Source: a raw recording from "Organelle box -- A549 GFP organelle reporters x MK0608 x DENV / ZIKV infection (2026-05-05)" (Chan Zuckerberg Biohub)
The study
Live A549 human lung adenocarcinoma cells carrying one GFP organelle marker and one mCherry virus reporter are imaged in 3D on a spinning-disk confocal, with or without virus, in the antiviral MK-0608 (blocks viral genome replication) or its solvent DMSO.

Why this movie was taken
It is one of 16 fields of well E3, uninfected with 30 µM MK-0608; companion wells are uninfected with DMSO (E2) and Zika-infected with DMSO (E4). Nobody chose it for what it shows. Top left: GFP-SEC61B (endoplasmic reticulum), maximum projection that may not span the whole cell depth. Top right: label-free phase, one plane. Bottom left: mCherry pAL17, a ZIKV translocation sensor; from general knowledge, such sensors sit in the endoplasmic reticulum and enter the nucleus once the viral protease cuts them. Bottom right: merge, GFP green, mCherry magenta. Four frames, at 0, 6, 12 and 18 h after the first, so cells can move, divide or detach unseen. 0.353 µm per pixel. Fluorescence has gamma 0.7 and fixed contrast, and the brightest parts can saturate; bleaching, drift and focus are uncorrected.

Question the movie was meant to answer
Without virus but with the drug, what do the cells, the endoplasmic reticulum marker and the sensor look like over 18 h, and does anything change?

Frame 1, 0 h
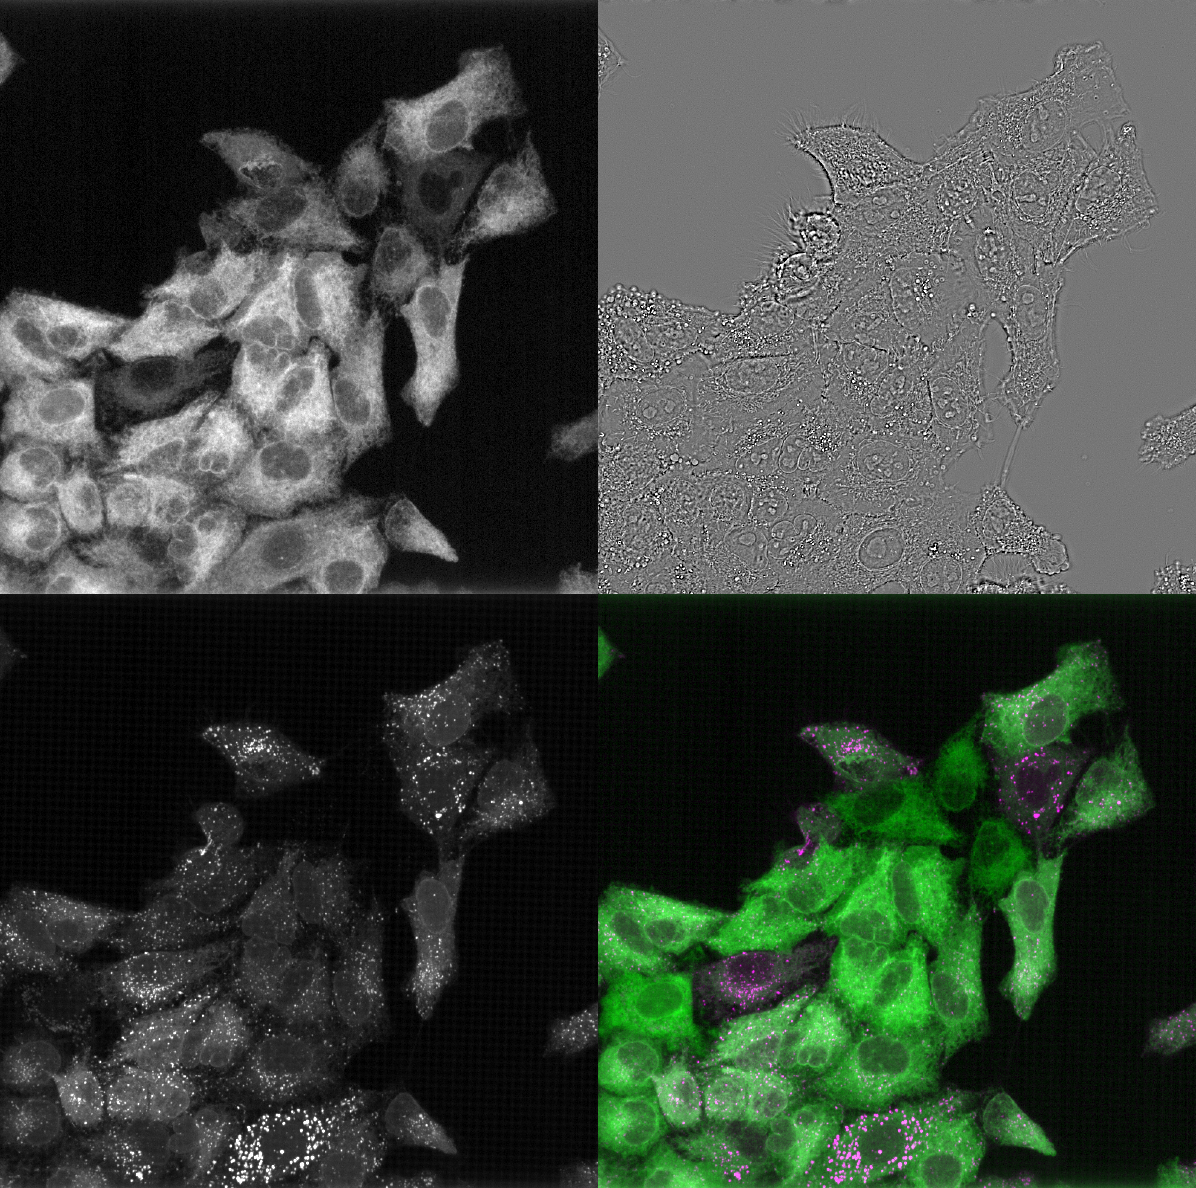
These A549 lung epithelial cells form a crowded island with a free edge, where cells can spread onto bare substrate. GFP-SEC61B, a membrane subunit of the ER's protein-import channel, fills a dense meshwork through each cytoplasm and rims the nuclei, because the nuclear envelope is continuous with the ER. Several nuclei are lobed or indented, a baseline irregularity of this line that cannot be blamed on virus.

The pAL17 sensor should stay tethered to the ER until a viral protease frees its mCherry to enter nuclei. MK-0608 blocks viral genome copying, so with no virus present this well tests whether the drug, or time in culture, alters cells or reporters.

At this first time point the cells look largely healthy: most are spread, with distinct nucleoli in phase. Two compact, rounded cells at the free edge could be dividing or loosely attached. Beside them, a sensor-rich spindle-shaped cell has a dark, jagged centre edged by crumpled ER instead of a smooth nuclear rim and shows no clear nucleolus, so it may be entering mitosis. The sensor forms a faint cytoplasmic haze plus bright puncta, densest in one large cell, where they surround a dark nucleus; no nucleus stands out as clearly sensor-filled, although several carry haze close to the cytoplasmic level. The puncta are probably lysosomal mCherry, which resists degradation, or aggregates. Expression is mosaic: some cells carry GFP with little sensor, while two sensor-positive cells have weak GFP, so each cell needs its own baseline.

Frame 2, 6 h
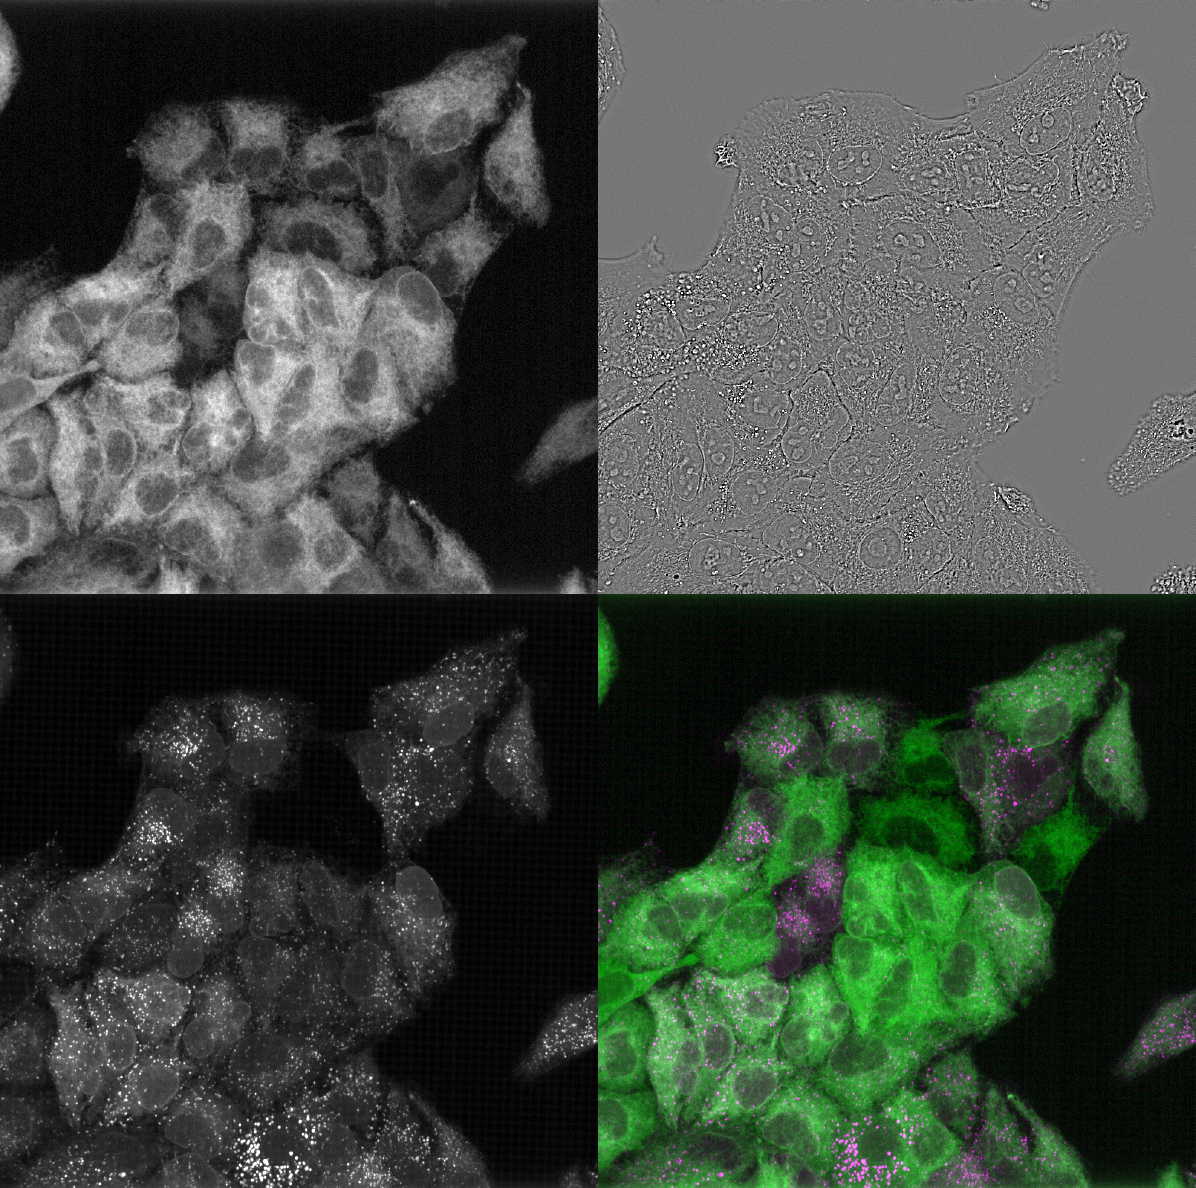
The island is spreading and closing its gaps, so uninfected A549 cells remain motile after these 6 h in MK-0608. Flat lamellae now smooth its outer margin, and the slender cell that stood apart on the right has probably broadened and joined its neighbours. The compact edge cells and the possibly mitotic cell beside them are gone from their places. Two flat cells with similar GFP, dense sensor puncta and clear nucleoli now sit near where the latter was, possibly its daughters, but a 6 h gap hides the event. Two adjacent sensor-positive, weak-GFP cells likewise sit near where one was.

GFP-SEC61B still marks a fine ER meshwork and continuous nuclear rims, with no obvious collapse or swelling. Sensor puncta persist in the large bright cell, and in several edge cells they gather beside the nucleus, where lysosomes often cluster, which modestly favours lysosomal mCherry.

A few nuclei, notably in that joined cell, show a sensor haze at or slightly above the level of thin cytoplasm around them. If this is the slender cell, its nuclear signal has not risen since 0 h. Typical nuclei hold about 0.9 of the surrounding sensor haze but only half of the surrounding GFP-SEC61B, so overlying ER probably explains only part of it, unless the two channels sample different depths; a little free mCherry could supply the rest. Without virus, this sets the reporter's background.

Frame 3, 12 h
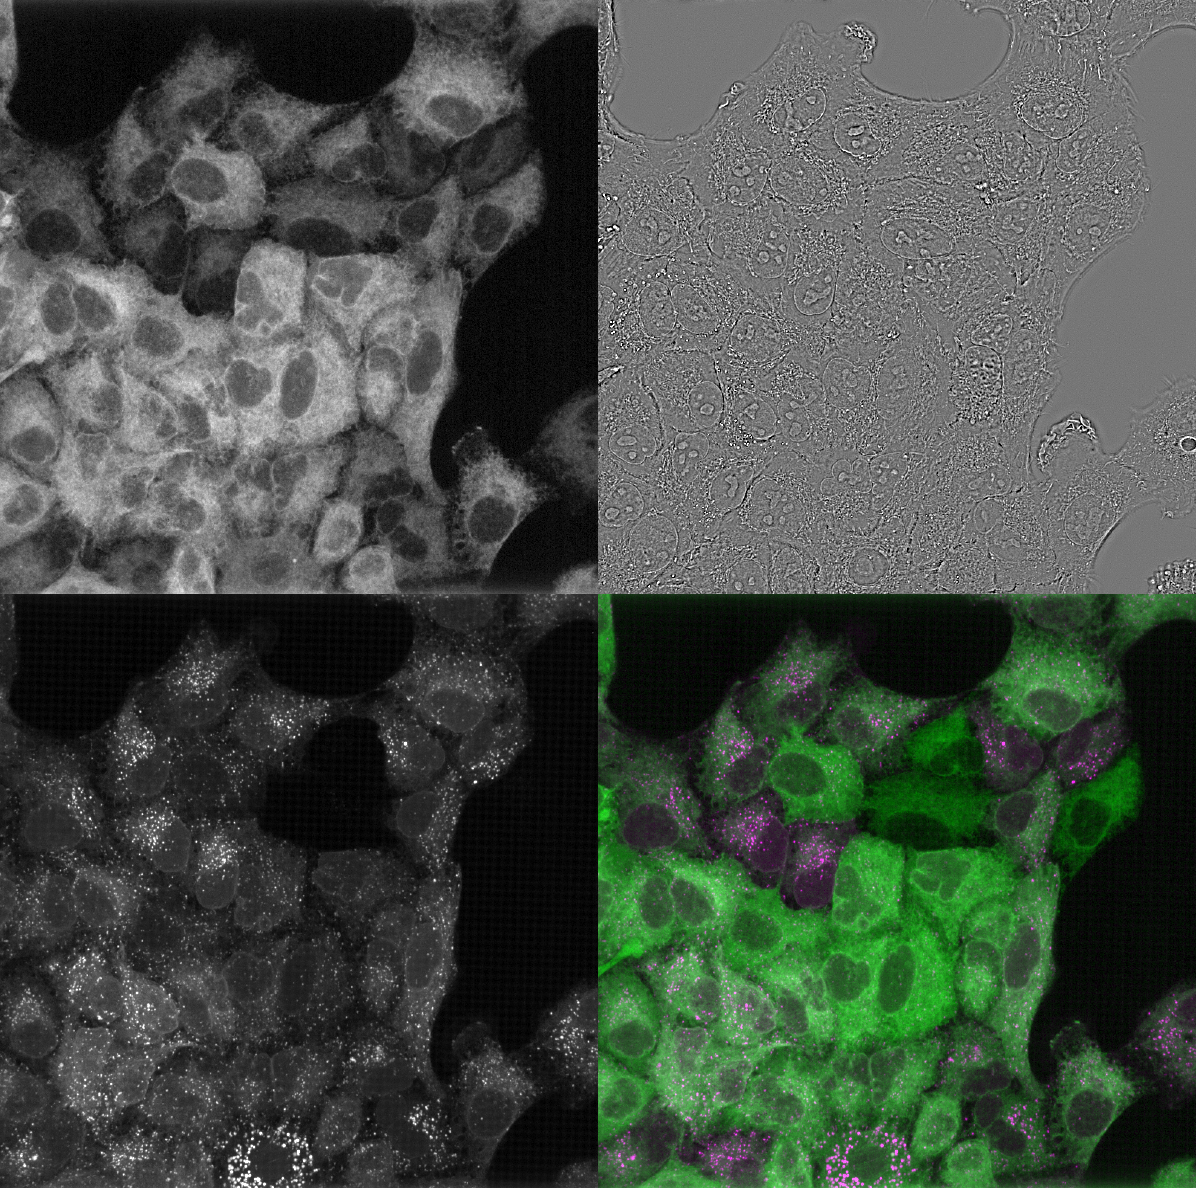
The uninfected cells keep migrating and reshaping after 12 h in MK-0608. The island now joins cell groups above, to its left and to its lower right, and its free margin forms smooth concave arcs, probably cells stretched between anchored neighbours under actomyosin tension. A folded ruffle on one lower-right edge cell shows active membrane.

GFP-SEC61B still outlines ER and nuclear envelopes, with no shared collapse or swelling. Small, compact GFP-bright cells now lie in the lower part of the island and could be recent daughters, although no mitosis is visible. One compact cell near the right margin is coarsely granular in phase, perhaps crowded or stressed; alone, it does not indicate a drug effect.

The adjacent sensor-positive, weak-GFP pair persists beside cells with almost no sensor, so the mosaic is stable. Near the upper right, where a single weak-GFP, sensor-positive cell lay at 6 h, two such cells now lie side by side, possibly from a second division. In the brightest sensor cell, puncta still ring a dark nucleus, showing that heavy sensor load alone does not fill it. Nuclear haze elsewhere stays faint, with no island-wide shift, as expected without viral protease.

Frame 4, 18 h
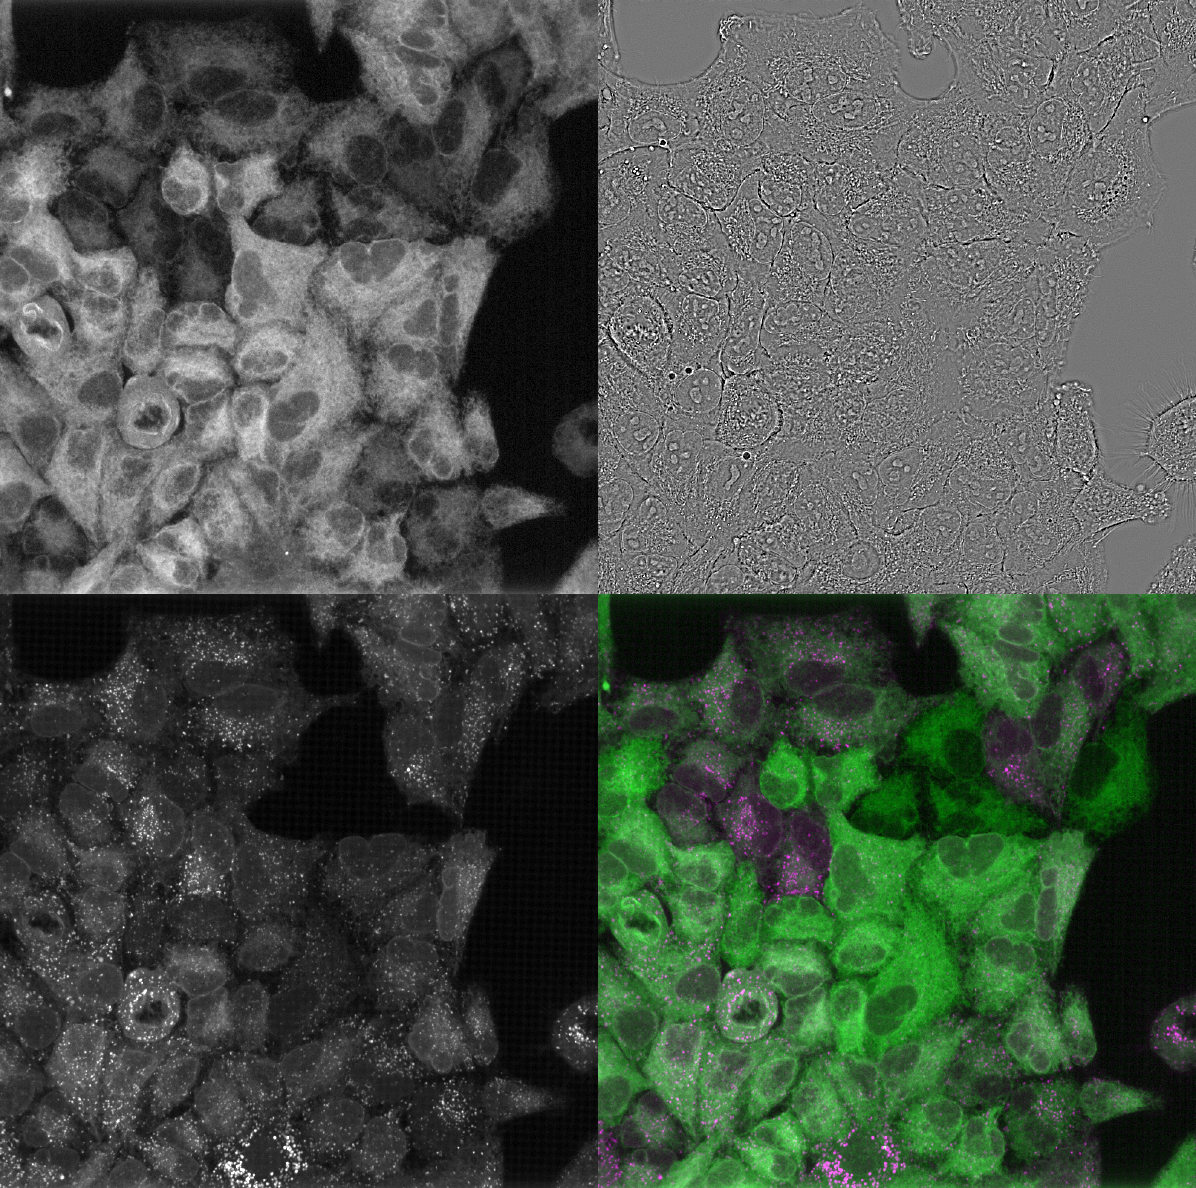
The uninfected cells are still cycling after 18 h in MK-0608. Two rounded cells in the left of the island are almost certainly in mitosis: GFP-SEC61B no longer outlines a smooth nucleus but forms a ring of ER around a dark, irregular centre, matching the zone around spindle and chromosomes that excludes ER membrane in other human cells (PMC9066052). Where one low-sensor, GFP-bright cell lay above the weak-GFP pair, two compact cells now sit side by side, probably its daughters. Division therefore probably helps explain the tighter packing. At the right margin, a cell has retracted into a rounded body on fine retraction fibres, either rounding for mitosis or losing adhesion.

The sensor also rings the centre of both mitotic cells. In the lower one it falls to about 0.37 of the ring, almost the same as GFP-SEC61B at 0.39. Free mCherry should spread inward once the nuclear envelope opens, so this favours a mainly intact membrane tether, though a small free pool would be diluted through the cell and could be missed.

Interphase ER, mosaic expression and faint nuclear haze persist without a shared shift. I see no obvious drug toxicity or sensor activation. Two uninfected DMSO fields also fill in, and one shows the same ER rings of mitosis at 18 h, so no gross drug effect is evident; subtle growth effects would need division counts.

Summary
These A549 cells carry two reporters in the ER. GFP-SEC61B sits in the ER membrane and nuclear envelope, while the pAL17 sensor should stay tethered to the ER unless a viral protease releases its mCherry.

At 0 h the cells form an island with a free edge, a fine ER meshwork, some lobed nuclei and mosaic sensor expression; one edge cell may be entering mitosis. By 6 h they spread and close gaps, and a weak-GFP, sensor-positive pair appears where one such cell had been, probably after division. By 12 h the island joins neighbouring groups and its margin is drawn into smooth arcs, probably by actomyosin tension. By 18 h the cells are packed more tightly. Two rounded cells are almost certainly in mitosis, with ER and sensor ringing a dark centre, and one margin cell has retracted onto fine fibres. Interphase ER stays a meshwork with nuclear rims throughout, and sensor puncta persist without a shared move into nuclei.

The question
Largely answered for gross changes. All four frames show motile cells, normal-looking ER and a sensor that is mainly cytoplasmic haze and puncta. What changes is ordinary culture behaviour: spreading and merging (6 and 12 h), then crowding and mitosis (18 h). Cells cover roughly 60% of the field at 0 h and 90% at 18 h; two DMSO fields go from about 61 to 88% and 72 to 86%, and mitotic cells appear there too. GFP dims by about a sixth in this field and in both DMSO fields, so the drug need not be the cause; thinner cells or bleaching could be. I see no widespread death, ER collapse or sensor activation.

The reporter's background is not zero: typical nuclei hold about 0.8 to 0.9 of the surrounding sensor haze, with no rise over time, and DMSO fields are similar. In two Zika-infected DMSO fields many nuclei fill with sensor (typical ratios about 1.5 and 4.5 at 18 h) and GFP-SEC61B gathers into bright clumps, so both readouts can report infection and neither does so here. Slower growth or mild toxicity cannot be excluded: each condition is one well, 6 h gaps hide most divisions and losses, and drug exposure before 0 h is unknown.

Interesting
1. One heavily loaded cell, recognisable by its single large nucleolus, stays near the bottom of the field in all four frames, shifting about 10 µm, its puncta ringing a relatively dark nucleus while its neighbours rearrange. It may be arrested or senescent. Low confidence: it is a single cell, and DMSO and infected fields hold similarly loaded cells, so the drug is not needed to produce it. Track it at shorter intervals, with EdU and senescence staining.

2. Sensor puncta lack matching GFP-SEC61B and often gather beside the nucleus. Lysosomes may receive the sensor by ER turnover, with mCherry surviving acid and proteases, as mCherry-type proteins do (PMC10085801), while GFP would be quenched there. Moderate confidence; aggregates remain possible. Test overlap with LAMP1, and whether blocking autophagy or lysosomal acidification changes the puncta.

3. Sensor-poor cells with GFP form a patch in every frame, sharply bounded by 12 and 18 h, and weak-GFP, sensor-positive cells stay paired from 6 h, with a possible second pair at 12 h. Daughters may inherit reporter expression, through differences in integration or silencing. Moderate confidence that expression is stable, lower for inheritance. Track lineages at 10-minute intervals, then sort, regrow and genotype the subclones.

